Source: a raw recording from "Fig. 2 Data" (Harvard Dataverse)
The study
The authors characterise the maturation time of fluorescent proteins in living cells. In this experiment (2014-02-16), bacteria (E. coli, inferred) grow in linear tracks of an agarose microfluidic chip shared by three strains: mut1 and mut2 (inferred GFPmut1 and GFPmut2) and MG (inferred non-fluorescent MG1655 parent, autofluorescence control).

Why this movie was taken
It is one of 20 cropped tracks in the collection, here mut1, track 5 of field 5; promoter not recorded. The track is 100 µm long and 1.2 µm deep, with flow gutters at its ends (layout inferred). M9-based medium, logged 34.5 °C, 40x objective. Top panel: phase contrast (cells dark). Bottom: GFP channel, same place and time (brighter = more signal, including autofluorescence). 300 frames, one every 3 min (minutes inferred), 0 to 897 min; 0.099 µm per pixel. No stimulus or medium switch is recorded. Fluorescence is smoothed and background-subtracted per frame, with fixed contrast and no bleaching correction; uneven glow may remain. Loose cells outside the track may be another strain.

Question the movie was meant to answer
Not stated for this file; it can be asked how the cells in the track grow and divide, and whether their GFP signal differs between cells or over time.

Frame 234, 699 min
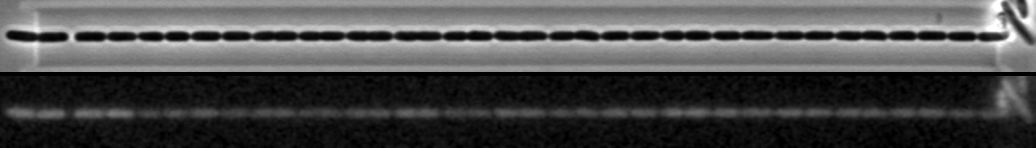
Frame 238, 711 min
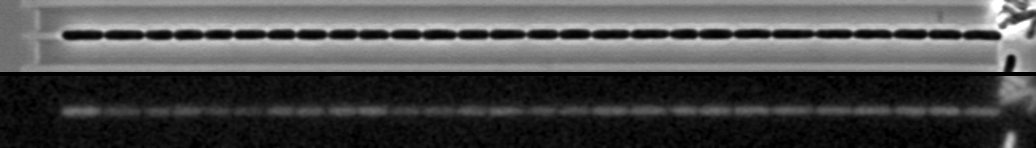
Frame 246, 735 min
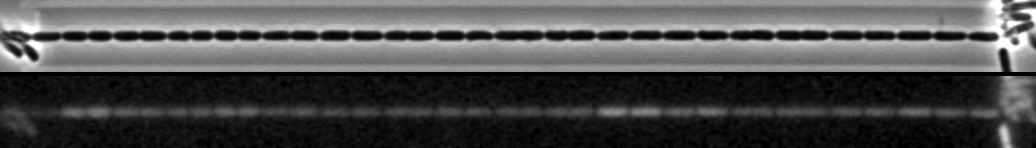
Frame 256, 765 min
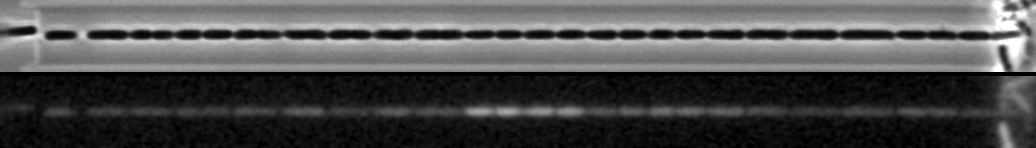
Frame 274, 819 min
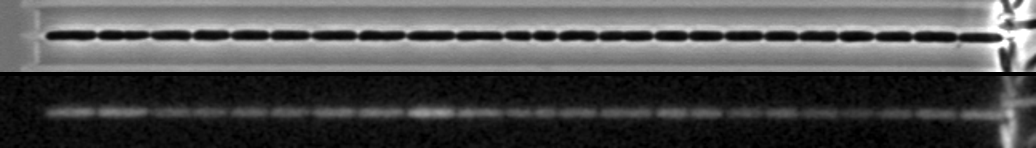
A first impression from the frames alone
Divisions come in waves although no synchronising stimulus is recorded. Seen: mean rod length rises and falls about once per doubling. Units drop from about 33 to 28 at 699-711 min with hardly any new constrictions, then rise to about 33 by 735 min; relatives split together near 864 and 897 min. The swing is nearly twice that expected for independent cells. Inference: the whole line descends from one or two cells living 2.5-3 h earlier, so narrow ancestry may repeatedly re-impose a shared cycle phase. Position-driven founder selection would then act as a synchroniser. A shared chip signal such as temperature or flow is the alternative.

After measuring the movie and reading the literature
Close kinship probably makes bacterial divisions come in waves
In all six tracks measured, each holding about 24 bacteria in single file, divisions come in bursts roughly once per doubling, most likely because the cells are recent descendants of a few founders and have not yet drifted out of step.

First, what was not shown. The cause is inferred: nobody altered ancestry here. The simulation matches only after timing noise is reduced, the factor was chosen on the same movie, and full measured noise falls short in 5 of 5 tracks. Simulated waves are also too regular. The kin-versus-distance comparison has no confidence interval.

What is seen is firm. I followed the septa through all 300 frames of the main movie: 410 divisions, doubling time 33 min, growth scatter per link below 1%. Near the reader's frames, 16 cells separate in frames 231-236, none in 237-241, then 17 in 242-249. Mean length swings by 7.4%, where 24 unrelated cells would give about 4.9%. Phase agreement exceeds random in 6 of 6 tracks, including the strain without GFP. The waves are not special to the last third of the movie.

Are cells told when to divide? In 15 of 15 track pairs, lengths, division rates and phases show no common timing at zero lag. Yet 2 of 15 pairs hold a fixed phase offset, and slow growth changes correlate in some pairs (up to 0.59). A weak shared influence remains open. So does a little neighbour coupling, because in the main movie third- and fifth-generation kin agree more when close.

Kinship fits best. The line is pushed out of its ends and few lineages survive: in the last third, on average fewer than five ancestors 90 min back and about two at 180 min, ignoring cells lost at the ends. Sisters are strongly in step, cousins moderately, and agreement fades over about five generations. At equal spacing, close kin agree more than other cells in 5 of 5 tracks tested. A line of uncoupled, unforced cells can make waves of this size and this kin decay with noise at three quarters of the measured value, and mixing cells from separate simulated lines removes the excess.

The reader's ancestry idea is therefore partly supported. 'Synchroniser' is too strong: the simulated swing shrinks with the square root of line length, as for a handful of independent clades, and synchrony followed the recency of ancestry only weakly.

The nearest work predicts short-lived growth oscillations from few founders and proposes imaging them; kin correlations are also known. What may be new is persistence over up to 15 h in a washed-out line, found in no open paper I searched; the source paper itself could not be read. The practical lesson: cells in one track are not independent samples of cell-cycle stage.

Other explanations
1. Shared chip signal (temperature, flow, focus): about 10% as main cause. Against: zero-lag length correlations lie within a shift null for 15 of 15 track pairs (P 0.11-0.94); division rates likewise (one-sided P 0.15-0.91); mean-phase real parts likewise (one-sided P 0.13-0.93). For: 2 of 15 pairs keep a fixed phase offset more than shifts allow (MG F1-1 with mut2 F3-5, 0.83; F5-5 with F5-2, 0.40; P below 0.01). Slow growth-rate changes correlate between some tracks (F5-5 with F5-4 0.59; F5-2 with F4-2 0.58, both slow near 370-390 min), though others are negative (to -0.33); no null was run for these. Weak common modulation of growth is therefore open. No temperature or flow log was available per frame.
2. Neighbour or micro-environment coupling: about 10%. Against: in the main movie cells six or more generations apart and closer than 15 um correlate at -0.10 (208 non-independent pairs). For: third- and fifth-generation kin agree more when closer than 15 um (0.25 against 0.12, 0.27 against 0.06), and close pairs of unknown ancestry show 0.25; the last may share ancestors from before the movie (inference).
3. Chance in unrelated cells: under 2%; R exceeds random phases in 6 of 6 tracks.
4. Segmentation or focus artefact: about 3%. Defocused frames exist but give one-frame spikes, not 33-min waves.
5. Synchrony left from loading: may contribute early; not separately tested.

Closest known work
NEAREST: PMC10696051 (Sci Rep 2023; passages opened). Same: theory that growth from a small inoculum oscillates while divisions are synchronous, lost after about 3 cycles at 22% CV; says size control can prolong this (citing Jafarpour 2019 PRL, not opened) and proposes time-lapse imaging as future work. Left as new: measured division waves over up to 15 h in a washed-out line whose ancestry keeps being renewed.
PMC9822260 and PMC7018508 (eLife 2022, 2020; passages opened). Same: kin correlations of cycle time, cousins above mother-daughter; main movie here: sisters 0.71, cousins 0.50, second cousins 0.23, mother-daughter 0.26. Differs: no waves in a confined line in the passages read; the second paper's own data are mammalian.
PMC13674858 (PLoS Comput Biol 2026; passages opened). Same: lane takeover in open-ended channels; 10% noise is added to its simulations to prevent synchronisation. Differs: no measured waves.
PMC10359894 (passages opened). Same: contiguous sub-lineages in a line of E. coli. Differs: promoter activity, not division phase.
PMC5740163 (passages opened). Same: E. coli in agarose lines. Differs: growth over 4 generations only.

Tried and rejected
Shared forcing: zero-lag tests of length, phase and division rate found no locking; fixed-offset phase and slow growth correlations were positive for some pairs and are listed under rivals. The same kind of phase measure finds sisters strongly in step (0.81). Simulations with full measured noise, with raw size-control fits, and with added grandmother-shared noise all under-predict the swing. Bottleneck-strength correlation was too weak to use. The detrended swing of the other tracks was NaN in a check and was recomputed in a check. Ancestor ages of other tracks are unreliable because cells are lost at the edges. NOT RUN: a confidence interval for the kin-versus-distance split, a null for growth-rate correlations, a kin analysis of MG, and a simulation test on a movie not used for choosing the noise factor.

